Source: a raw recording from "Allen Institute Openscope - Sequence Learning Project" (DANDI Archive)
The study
Head-fixed mice on a running wheel passively watched three 2 s natural movie clips (A, B, C) while two-photon microscopy imaged four visual cortical areas at two depths each. It asks whether neurons come to predict a trained A-B-C sequence, and whether any such prediction is shared across areas.

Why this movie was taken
It is one excerpt of many, not chosen for its content, from a random-order session after three recorded training sessions. Awake female mouse 677038 (116 days, Cux2-CreERT2;Camk2a-tTA;Ai93(TITL-GCaMP6f)); posteromedial visual cortex (PM), 171 µm deep, 17 min into the session. GCaMP6f in upper-layer excitatory neurons brightens when a cell fires. Left: fluorescence, fixed contrast. Right: same field as dF/F against each pixel's median in this clip, 0% (black) to +40% (white); steady brightness is therefore removed. Flickering speckle is noise. 142 frames, about 0.42 s apart, 0-59.26 s; 4 raw frames averaged, smoothed; pixels 1.18 µm. Motion-corrected by the authors; no bleaching correction. Running speed 0 throughout. Onsets (s): A 2.8, 4.8, 6.8, 12.8, 14.8, 16.8, 22.8, 28.8, 36.8, 50.8; B 18.8, 34.8, 40.8, 52.8, 56.8; C 0.8, 24.8, 26.8, 32.8, 38.8, 42.8, 46.8, 48.8, 58.8; grey -1.2, 8.8, 10.8, 20.8, 30.8, 44.8, 54.8.

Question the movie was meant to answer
Does fluorescence in this field change over the minute, where and when, and does any change relate to the clips or grey screen?

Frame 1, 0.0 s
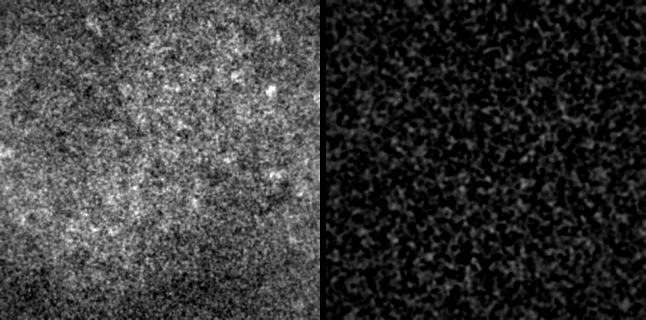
The tissue is layer 2/3 of area PM, a higher visual area, where Cux2-lineage excitatory neurons carry GCaMP6f. When such a cell fires, calcium enters through voltage-gated channels, binds the sensor and brightens it within roughly a hundred milliseconds; the signal then decays over several hundred milliseconds or more, so each 0.42 s frame reports recent spiking rather than single spikes. Between the cell bodies lies neuropil, a mesh of labelled dendrites and axons whose pooled signal follows the activity of many cells. In other studies, upper-layer neurons fire sparsely, and responses to a natural movie are selective and vary between repeats, also with arousal. This mouse knows the clips from training, but here their order is random, so the minute can test for responses to clips or grey, while a learned prediction would be hard to isolate.

At this moment the screen is grey, 0.8 s before clip C, and the mouse is still. The population looks quiet: dF/F shows only fine, low speckle, with no soma-sized patch standing above it. The few brighter spots in raw fluorescence, absent from dF/F, therefore reflect steady brightness, probably from higher resting calcium or more indicator, rather than new firing. Diffuse baseline fluorescence dominates, so weak or single-spike activity could go undetected.

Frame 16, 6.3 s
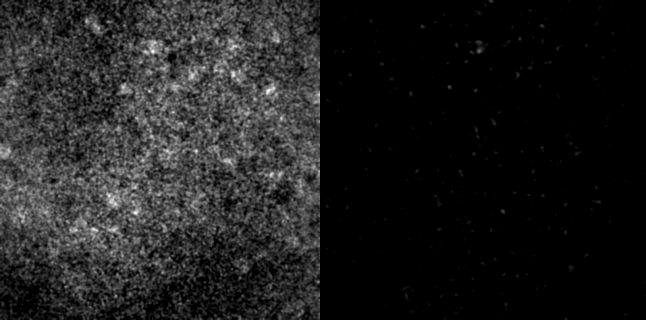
Three neurons probably fire together 0.7 s into the second A: at 5.5 s one soma in the upper left, one at the left edge and, more weakly, one in the upper right brighten in a single frame against a falling background. By 5.9 s the first two keep about a quarter of their peak, as fast GCaMP6f decay after a short burst would leave. Earlier, at 3.4 s, 0.6 s into the first A, a cell near the upper-right corner brightens, and a ring-shaped soma low in the field does so weakly; GCaMP typically fills cytoplasm around a darker nucleus. At 6.3 s a faint upper-middle patch barely clears the noise, too little to call firing. The 5.5 s cells did not respond clearly to the first A, so no repeatable response is shown yet.

Field-wide fluorescence also rises and falls rather than settling. It is high 0.5-0.9 s into clip C, low by 1.3 s, recovers as the first A starts, dips by 4.2 s, is high again just after the second A begins (5.0 s) and is lowest at 6.3 s, 1.5 s into that clip. Labelled and poorly labelled tissue shift by nearly the same absolute amount. Light from the screen reaching the detector would do that; pooled neuropil activity should change labelled tissue more.

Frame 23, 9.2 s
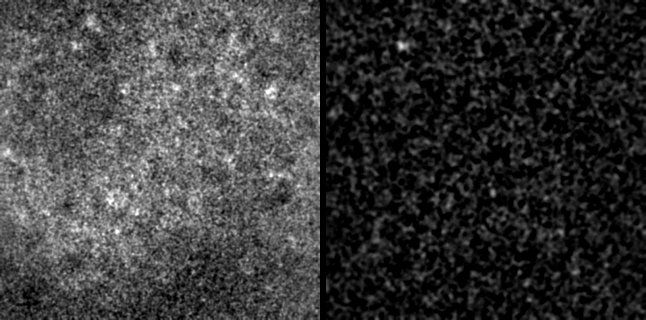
Two neurons that fired 0.7 s into the previous A probably fire again at the same point of this one. At 7.6 s, 0.8 s into the third A, the left-edge and upper-left somata from 5.5 s brighten together; the edge cell still holds over a third of its peak at 8.0 s and both have faded by 8.4 s, which fits short bursts followed by fast GCaMP6f decay. A shared preference for a moment in A is therefore possible, though the first A drew no clear response. Different cells fire at other times: one near the upper-right corner at 8.0 s, 1.2 s into A, and an upper-left soma at 9.2 s, 0.4 s into grey.

Field-wide fluorescence peaks at 7.1 s, bottoms at 8.4 s, late in the clip, and recovers by 9.2 s in grey. The second and third A clips thus produce the same fall to a low about 1.5 s in, which supports a link to the clip. The change is again similar in labelled and poorly labelled tissue, so monitor light leaking into the detector is likelier than axial movement, with a neuropil share possible.

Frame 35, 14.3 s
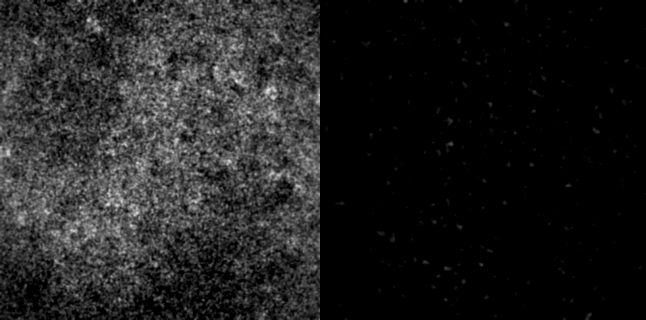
Several neurons probably fire during grey, some over several frames. The upper-left soma from 9.2 s is nearly gone within 0.4 s and dark by 10.1 s. An upper-right cell peaks at 10.5 s and declines through 10.9 and 11.3 s, and a neighbour follows at 11.8-12.2 s; such graded signals fit longer bouts of calcium entry. A left-side soma lights up at 12.2 s. At 12.6 s two other left-side somata and one at the right light up together, and two of the three remain bright at 13.0 s, across A's onset. They begin about 0.2 s before A, so this looks spontaneous; one such coincidence cannot show anticipation. At 13.4 s, 0.6 s into A, a lower-right soma brightens modestly, a possible response.

The whole field stays mildly raised through four seconds of grey, apart from a short dip near 11.3 s, then falls within the first 1.5 s of A. It is so low at 14.3 s that almost every pixel lies below its median. This matches the lows late in the second and third A clips, strengthening the link to the screen. The dark, poorly labelled patch at the right also dims, while several somata stay recognizable. That favours a shared background, such as monitor light, over a large focus shift, though falling neuropil activity could contribute.

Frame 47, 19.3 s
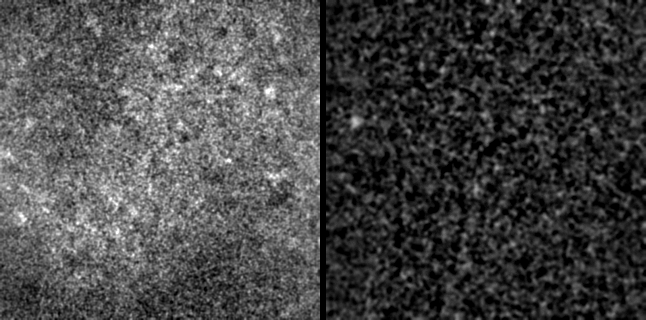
Individual neurons begin to repeat with clip A. The lower-right soma that brightened early in the previous A does so again 0.3-0.8 s into the next (15.1-15.6 s) and 0.4 s into the one after (17.2 s), fading in between; three successive A clips make a response to early A plausible. A right-side soma brightens near the end of A, at 14.7 s and again as A gives way to B (18.9 s), as though another cell followed a later moment of the clip. The early upper-left and left-edge pair is only weakly raised 0.9 s into A at 17.7 s. A left-side soma that also fired at 12.6 s starts at 18.9 s, 0.1 s into B, and stands well above the field at 19.3 s; with so early a start, late-A drive cannot be separated from a response to B. A right-edge soma at 16.8 s probably fires too, as A restarts.

Field-wide fluorescence repeats its course with each A, up near onset and low about 1.5 s in, then climbs highest in this interval 0.5 s into B. The dim, poorly labelled tissue brightens as much, which fits clip-dependent monitor light; summed neuropil responses may add a part.

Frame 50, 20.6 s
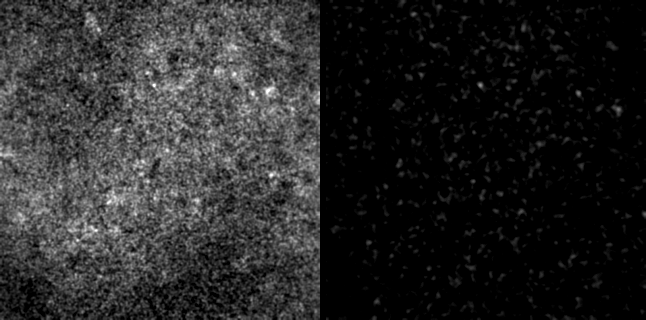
Two neurons in the upper right of the field probably fire together midway through clip B. At 19.8 s, 1.0 s into the clip, the right-hand cell shows a small bright core and the other is only slightly raised; by 20.2 s both stand out as whole somata in dF/F and raw fluorescence, saturating the +40% scale. A build-up over two frames at fixed positions fits calcium entry during short bursts. By 20.6 s the right-hand cell keeps about a quarter of its peak and the other about a tenth. Other bright cells in this field fade as quickly, so this is ordinary GCaMP6f decay after a brief burst rather than a sign of movement. The left-side soma from 19.3 s has already faded by 19.8 s, so different cells are active at different moments of B; only repeats can show whether they prefer it.

Field-wide fluorescence stays high until 20.2 s, then falls abruptly 1.8 s into B. Late lows are therefore not unique to A, but this one comes later, as clip-specific monitor light or neuropil activity could produce.

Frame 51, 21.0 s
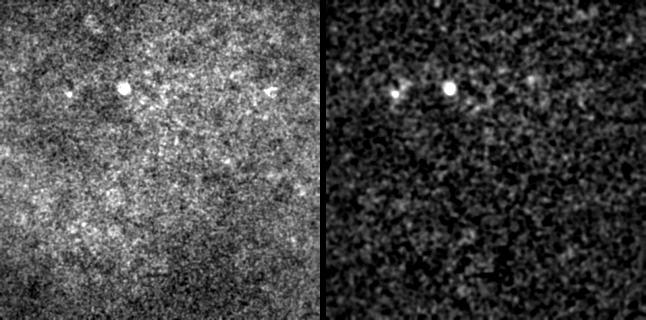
Two structures in the upper left of the field probably fire strongly as the screen turns grey. Neither stood out at 20.6 s; by 21.0 s one is a compact, filled soma bright in both raw fluorescence and dF/F, saturating the +40% scale. It sits where the upper-left soma fired during the second and third A clips, so this cell is not driven by A alone. The other is a smaller bright core with a fainter patch beside it, perhaps part of a soma or a nearby process. So large and local a rise within one frame fits burst-driven calcium entry, not the field-wide swing. The frame falls only about 0.2 s after onset, so late-B drive, a response to B ending and spontaneous firing all remain possible. Two upper-right cells also begin to brighten.

The field jumps from a low to one of its highest levels so far in the same step, including its poorly labelled lower part, though more so in its upper, better labelled half. Screen light may contribute, and the unevenness allows some neuropil activity. The two upper-right neurons of mid-B do not return with this background, which favours genuine decay of their signals over masking at 20.6 s.

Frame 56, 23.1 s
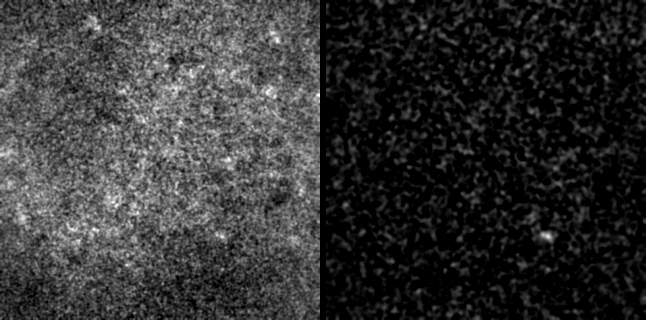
Two neurons in the upper right probably fire during grey. One is faint at 21.0 s, clear at 21.4 and 21.9 s, and gone by 22.3 s. Its neighbour begins weakly at 21.0-21.4 s, peaks at 21.9 s and fades through 22.3 and 22.7 s. These staggered, multi-frame rises and declines fit separate bouts of calcium entry and GCaMP6f decay, with no new visual onset to drive them, so spontaneous firing or a late aftereffect of B is plausible. The first also brightened in the earlier grey period (11.8-12.2 s), as did a left-side soma now active again at 22.3-22.7 s, but that cell has fired around clip changes too. The upper-left pair from 21.0 s decays within two frames, as brief bursts should.

At 23.1 s, 0.3 s into A, the lower-right soma that fired early in the three previous A clips brightens again, and more strongly. A fourth consecutive response at the same clip phase makes a preference for early A more convincing.

After the brief peak at 21.0 s the field settles at the mildly raised level seen in the earlier grey, and stays there until A begins. A steady screen giving a fairly steady background again fits monitor light.

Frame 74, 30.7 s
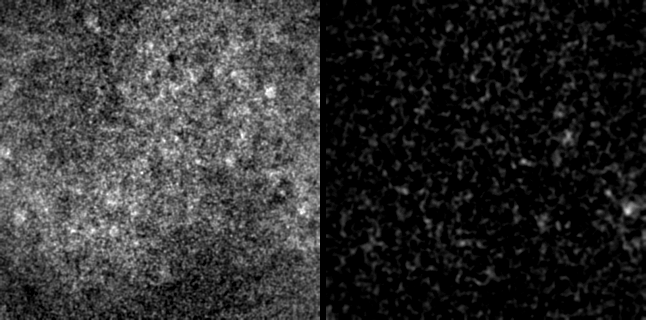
The population stays sparsely active through A, C, C and A, while the shared background again moves with the clips. The lower-right soma is still bright at 23.5 s, 0.7 s into A, and gone by 24.0 s, completing a two-frame burst; it does not stand out 0.6 s into the next A, so its response to early A is not obligatory. At 24.8 s, as A ends, a right-side soma, a left-side soma and one near the top brighten together. The right-side cell was also active at the end of A at 14.7 and 18.9 s, which suggests a preference for late A. An upper-right neuron that fired in mid-B brightens at 25.6 s, in C, so it is not selective for B. At 30.7 s a soma near the right edge probably fires, bright in both raw fluorescence and dF/F, with a fainter patch further inward.

Almost every pixel falls below its median by 24.4 s, late in A, matching earlier A clips. Fluorescence is raised early in each C and low after about 1.3 s, so the late dip is not confined to A or B. The next A has a shallower low at 30.3 s and has recovered by 30.7 s, 1.9 s in; earlier A clips also turned upward at that point, so the cycle holds.

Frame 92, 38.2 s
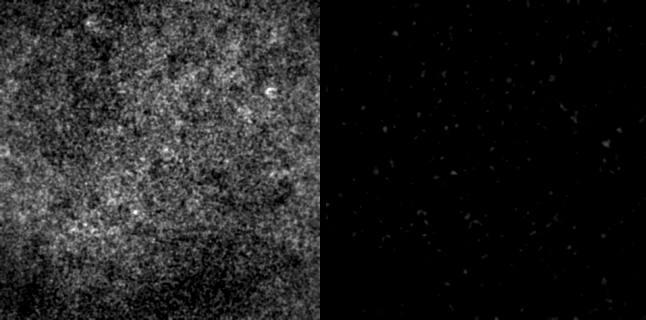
One neuron at the left edge fires the strongest event of this interval, 0.7 s into grey. At 31.5 s its soma saturates dF/F, with two weaker cells nearby, and less than a quarter of the signal remains by 31.9 s. With no moving image to drive it, spontaneous firing or a response to the change to grey is possible. The right-edge soma from 30.7 s is still lit at 31.1 s and returns weakly at 32.8 and 34.5 s; active in A, grey and C, it gives no sign of clip selectivity. A lower-left soma fires alongside it at 34.5 s. The right-hand cell of the first B is faintly raised at 36.1 s, 1.3 s into this B, a weak hint of repetition.

At 37.0 s, 0.2 s after B gives way to A, the small upper-left structure that flared when the previous B ended lights up again at the same place. B was followed by grey then and by A now, so the end of B, rather than what follows it, probably drives it.

The shared background is high early in C and B and just after A's onset, then very low 1.4 s into A. The poorly labelled lower tissue dims too, yet a steadily bright upper-right soma keeps its ring shape. This argues against a large loss of focus and fits clip-dependent monitor light, perhaps with falling neuropil activity.

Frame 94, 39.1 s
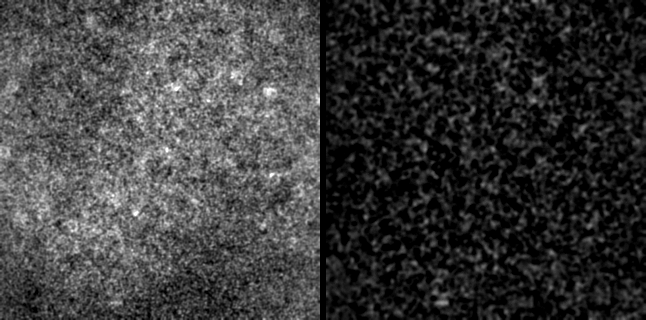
The shared background rises as A gives way to C, but no neuron clearly joins it. Fluorescence lifts only slightly at 38.7 s, around the end of A, then markedly by 39.1 s, 0.3 s into C, when dF/F becomes a fine mesh across almost the whole field. The poorly labelled lower tissue brightens as well, so clip-dependent monitor light fits. A fast, pooled neuropil response to C's onset is also possible, because visual drive normally reaches cortex well within 0.3 s.

The upper-right ringed soma stays in place but looks more filled, while a steady upper-left soma fades against the rising background. A slight focus shift may therefore contribute to the change. No soma-sized patch stands clearly above the mesh; a small streak near the lower edge appears in one frame and is too small to call a firing cell. Any response to C in this first 0.3 s is thus shared or too weak to resolve.

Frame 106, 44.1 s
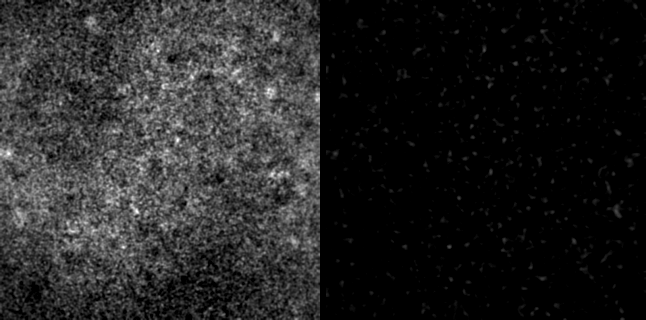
One upper-left neuron probably fires a sustained burst as C gives way to B. Its steadily visible soma is faint at 39.9 s, begins to brighten at 40.3 s, 1.5 s into C, saturates both signals at 40.8 s, and declines through 41.2 s to its usual dim outline by 41.6 s. A graded rise and fall over several frames at one position fits calcium entry and GCaMP6f decay, not the field-wide swing or a brief movement. It starts before B, so late-C drive or spontaneous firing is likelier than a response to B.

At 42.9 s, as this B gives way to C, the small upper-left structure that lit up when the two previous B clips ended does so again, more weakly. The three B clips were followed by grey, A and C, so the last part of B or its ending is the common factor. The structure is silent at other clip changes so far, which makes this the most repeatable single-cell response yet. At 43.3 s a right-side cell or process brightens weakly and irregularly, too little to call firing.

The shared background is high 0.8 s into B, low by 1.6 s, moderate 0.5 s into C and very low by 1.3 s. These levels resemble earlier B and C clips, and the poorly labelled lower tissue follows, strengthening the case for clip-dependent monitor light, possibly with pooled neuropil responses.

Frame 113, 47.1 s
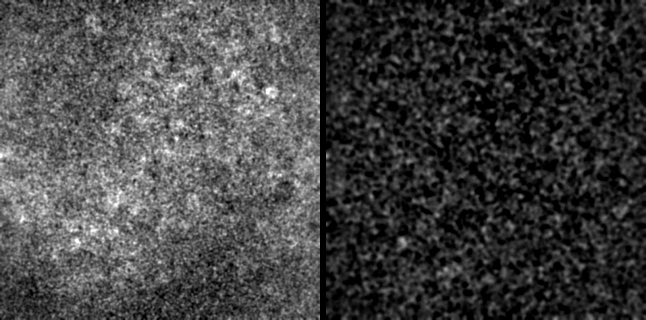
One neuron at the left edge probably fires a strong burst 0.6 s into grey, as it did 0.7 s into the previous grey period. Its soma does not stand out at 45.0 s, becomes a round, filled body saturating dF/F at 45.4 s and bright in raw fluorescence, retains about 40% at 45.8 s and is gone by 46.2 s, as GCaMP6f decay would predict. The cell lies whole within the field and returns at the same place. Grey followed A the first time and C now, so a delayed response to the grey screen or to a clip ending is possible; the earlier grey presentations drew nothing from it, and two coincidences do not settle it.

The shared background is very low late in C, recovers to a moderate level within 0.2 s of grey and holds there, then climbs further by 47.1 s, 0.3 s into the next C. This repeats the rise at 39.1 s, supporting an onset-linked increase in C, either brighter monitor light or a pooled neuropil response. A lower-left cell brightens weakly in that frame, too little to call firing; a cell near the upper-right corner does the same at 46.7 s, before C begins.

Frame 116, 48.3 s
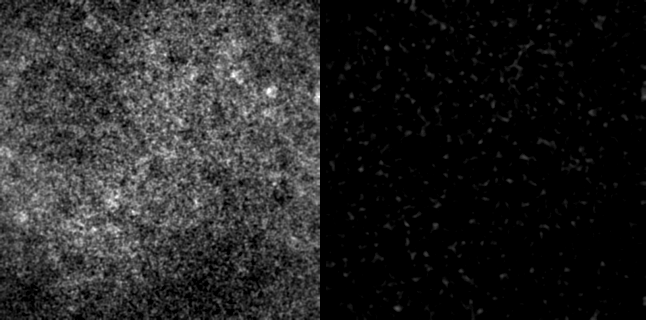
One compact neuron in the upper middle of the field probably fires a burst 0.7 s into clip C. It is absent at 47.1 s, saturates both raw fluorescence and dF/F at 47.5 s with a short extension on one side, and keeps about a fifth of its signal at 47.9 s before vanishing by 48.3 s. That is the same pace of fading as other bright cells in this field, so a brief burst explains it without movement or a passing object. The ringed upper-right soma persists throughout, so field-wide focus loss does not explain it either. No matching flare was noted in earlier C clips, so there is no support for a C response.

The shared background is raised until 47.5 s, falls by 47.9 s and is very low by 48.3 s, 1.5 s into C. This repeats the early high and late low of earlier C clips, again fitting clip-dependent monitor light, with pooled neuropil activity unresolved.

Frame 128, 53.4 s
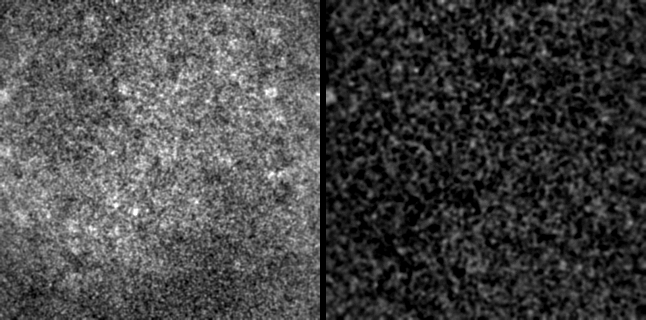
The upper-middle neuron that flared at 47.5 s probably fires again, and for longer. It lights up at the same place at 48.8 s, just as one C gives way to the next, saturates dF/F at 48.8 and 49.2 s, fades through 49.6 s and is lost in the noise by 50.0 s. Repetition at a fixed position with a graded decline over three frames is what calcium entry and GCaMP6f decay predict, and rules out a passing object. Its two bursts fall at different phases of C, so it shows no lock to the clip. At 50.9 s a lower-left soma probably fires, but 0.1 s after A's onset late-C drive or spontaneous activity is likelier than a response to A; it is gone by 51.7 s. At that moment, 0.9 s into A, the upper-left and left-edge pair that fired early in the minute is weakly raised once more, and the edge cell brightens modestly again at 53.4 s, in B. The lower-right soma that fired early in four earlier A clips stays silent.

The background is high early in C, lowest at 52.5 s, 1.7 s into A, and high again 0.6 s into B. The upper-right soma persists, arguing against large focus loss. Clip-dependent monitor light still fits best, with pooled neuropil activity unresolved.

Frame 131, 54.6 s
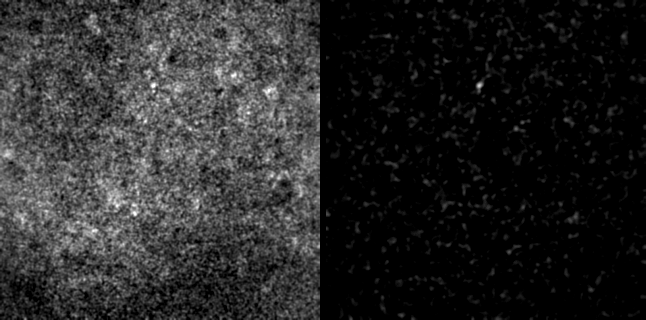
The shared background repeats its course from the first B clip, while at most one small structure looks active. Fluorescence stays raised at 53.4 and 53.8 s, eases at 54.2 s and drops sharply at 54.6 s, 1.8 s into B; the first B also fell between 1.4 and 1.8 s. The poorly labelled lower tissue dims too, while the upper-right soma keeps its place and several others stay recognizable. A repeatable time course without obvious focus loss fits clip-dependent monitor light, although pooled neuropil responses to the same B frames could follow it too.

A compact body in the upper middle appears faintly at 54.2 s and strengthens at 54.6 s, with a thin, faint extension, as the background falls. Rising over two frames at a fixed position, it probably reflects calcium entry into a small soma or a dendrite crossing the plane, late in B. Slight movement cannot be excluded, and no preference for B is shown. The left-edge patch from 53.4 s is gone by 53.8 s, so firing there remains doubtful.

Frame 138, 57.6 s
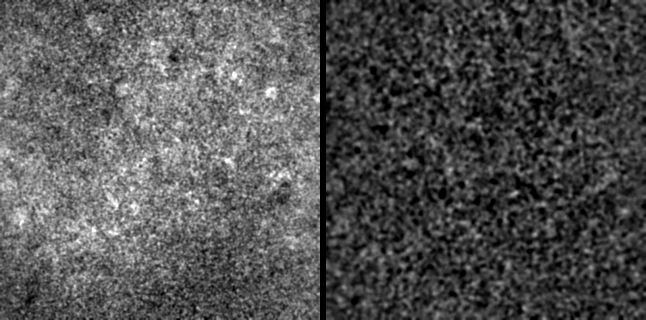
Two neurons seen earlier probably fire again in turn as B gives way to grey. At 55.1 s, 0.3 s after B ends, the small upper-left structure fills and saturates dF/F, bright in raw fluorescence too. It lit up at the same place as each of the three previous B clips ended (21.0, 37.0 and 42.9 s), whether grey, A or C followed, and not clearly at any other time. A response to the last part of B, or to its ending, is therefore well supported. At 55.5 s, 0.7 s into grey, the left-edge soma that fired 0.6-0.7 s into the two previous grey periods fires a third time, after B now rather than A or C. A delayed response to grey is plausible, although the three earlier grey presentations in view from their start drew nothing from it. Both signals fade within a frame or two, as brief bursts should. The upper-middle body from 54.6 s is also mostly gone by 55.1 s.

Shared background lifts at grey onset and holds a level near that of earlier grey periods until 56.7 s, then climbs at 57.2 s and strongly by 57.6 s, 0.8 s into B, including poorly labelled tissue. All five B clips are now high early, supporting clip-dependent light, with a share of pooled neuropil responses possible.

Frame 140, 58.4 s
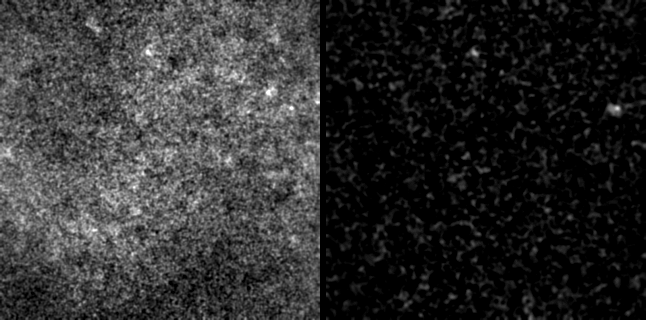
A neuron near the right edge probably fires again midway through clip B. It is barely raised at 58.0 s and clear at 58.4 s, 1.6 s into the clip, as the background falls, a build-up that fits calcium entry. It sits at the position of the right-hand cell that fired 1.0-1.4 s into the first B and was faintly raised 1.3-1.8 s into the second, so a preference for mid-B is supported, with response size varying widely between repeats. At 58.0 s, 1.2 s into the clip, a soma near the upper-right corner fills brightly in both raw fluorescence and dF/F, then is gone by 58.4 s. This is not the partner cell of the first B; it also fired late in the third A (8.0 s) and more weakly in grey at 46.7 s, so it is not selective for B. The steady upper-right soma persists, arguing against focus loss. A small upper-middle body brightens modestly at 58.4 s.

The shared background falls from its highest level of the minute to slightly below the median by 1.6 s into B, as in earlier B clips, again fitting clip-dependent monitor light or pooled neuropil responses.

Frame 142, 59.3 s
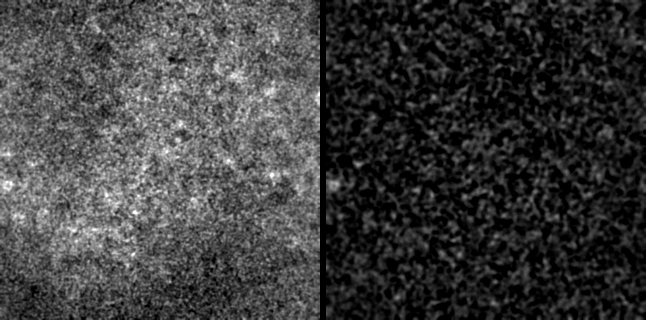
The right-edge neuron finishes what was probably a short burst as B gives way to C. Its filled soma at 58.4 s shrinks to a faint ring by 58.8 s, about half its peak, and is lost in the raised background by 59.3 s, as GCaMP6f decay would predict. The weak upper-middle body fades too. The small upper-left structure that answered the end of the four earlier B clips stays silent after this one, so even this response is not obligatory. At 59.3 s, 0.5 s into C, a ring-shaped left-edge soma brightens and has probably just fired.

The shared background is low as C begins and raised 0.5 s later, including poorly labelled tissue, as in earlier C clips. Over the minute this field-wide cycle follows each clip with its own time course, while grey stays near one level. It changes labelled and poorly labelled tissue by nearly equal amounts, so monitor light is its likeliest main source, with a smaller neuropil share unresolved. Single neurons fire sparsely and briefly, yet some return to the same moment of a clip: one at the end of B, one in mid-B, one early in A. Random order leaves sequence prediction untested here.

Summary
In layer 2/3 of PM, firing excitatory neurons admit calcium, which brightens GCaMP6f. Labelled dendrites and axons between them add a pooled neuropil signal. Two patterns appear over the minute.

Individual somata brighten sparsely, usually for one or two frames; large signals typically keep about a quarter of their peak 0.42 s later, as short bursts with GCaMP6f decay would. Several cells return to the same moment of a stimulus. A small upper-left structure fires as B ends (21.0, 37.0, 42.9, 55.1 s). A right-hand cell fires in mid-B (19.8-20.2 and 58.4 s, faintly 36.1 s), and a lower-right cell early in A (13.4, 15.6, 17.2, 23.1 s). A left-edge cell fires 0.6-0.7 s into grey (31.5, 45.4, 55.5 s). Others fire without such order, such as an upper-middle cell at 47.5 and 48.8-49.6 s.

The whole field also rises and falls with the clips, by nearly the same absolute amount in labelled and poorly labelled tissue. Monitor light reaching the detector is therefore the likeliest main source, with a smaller neuropil share. The mouse never ran, so locomotion does not explain it.

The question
Yes: fluorescence changes, and both components relate to the stimuli. Each clip has its own field-wide time course: A falls from its onset to a low near 1.5 s, B is high from 0.5 to 1.3 s, C is high until about 0.9 s and then low. Grey stays close to one level. Clip identity and phase predict roughly three quarters of the frame-to-frame variance. Two other sessions of this mouse, one of them its first training session, show the same time courses, so they are not evidence of learning.

Single cells also relate to the clips. Of 45 active sites, 16 favour one stimulus and phase beyond shuffled labels at p < 0.05, where about two are expected. The B-end and mid-B cells survive correction for all sites; the A and grey cells are suggestive. Responses are unreliable: the B-end structure misses the last of five B clips, the A cell the last three of ten A clips. Elsewhere, visual cortical neurons likewise answer natural movies in sparse, well-timed episodes of variable strength [PMC8397750]. Many single spikes go undetected in this mouse line [PMC8060029], so a silent cell may have fired weakly. Sequence prediction is not tested.

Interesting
1. The B-end structure responds whether grey, A or C follows. In a session a week earlier, a structure at the same place in the aligned field lit up at the end of five of six B clips. Its signal may reflect the last frames of B or the clip's offset; confidence that it is tied to B is high. Show B cut short or frozen on its last frame, and compare timing.

2. Two cells, one at the left edge and one in the upper left, fired together in successive A clips (5.5 and 7.6 s) and were weakly raised at that phase in some later ones. Shared visual drive is likelier than movement, because in-plane shifts stayed below half a micrometre, but the strong responses came early and weakened, perhaps through adaptation. The upper-left cell also fired after B, so it is not selective for A. Confidence is moderate. Track both across all A presentations in the session.

3. The background cycle could hide real neuropil responses. Two clips examined from other mice in area AM lacked a comparable cycle, so it may depend on light shielding in this preparation. Confidence in a main light source is moderate to high. Record with the laser shuttered while the clips play, and subtract that trace.

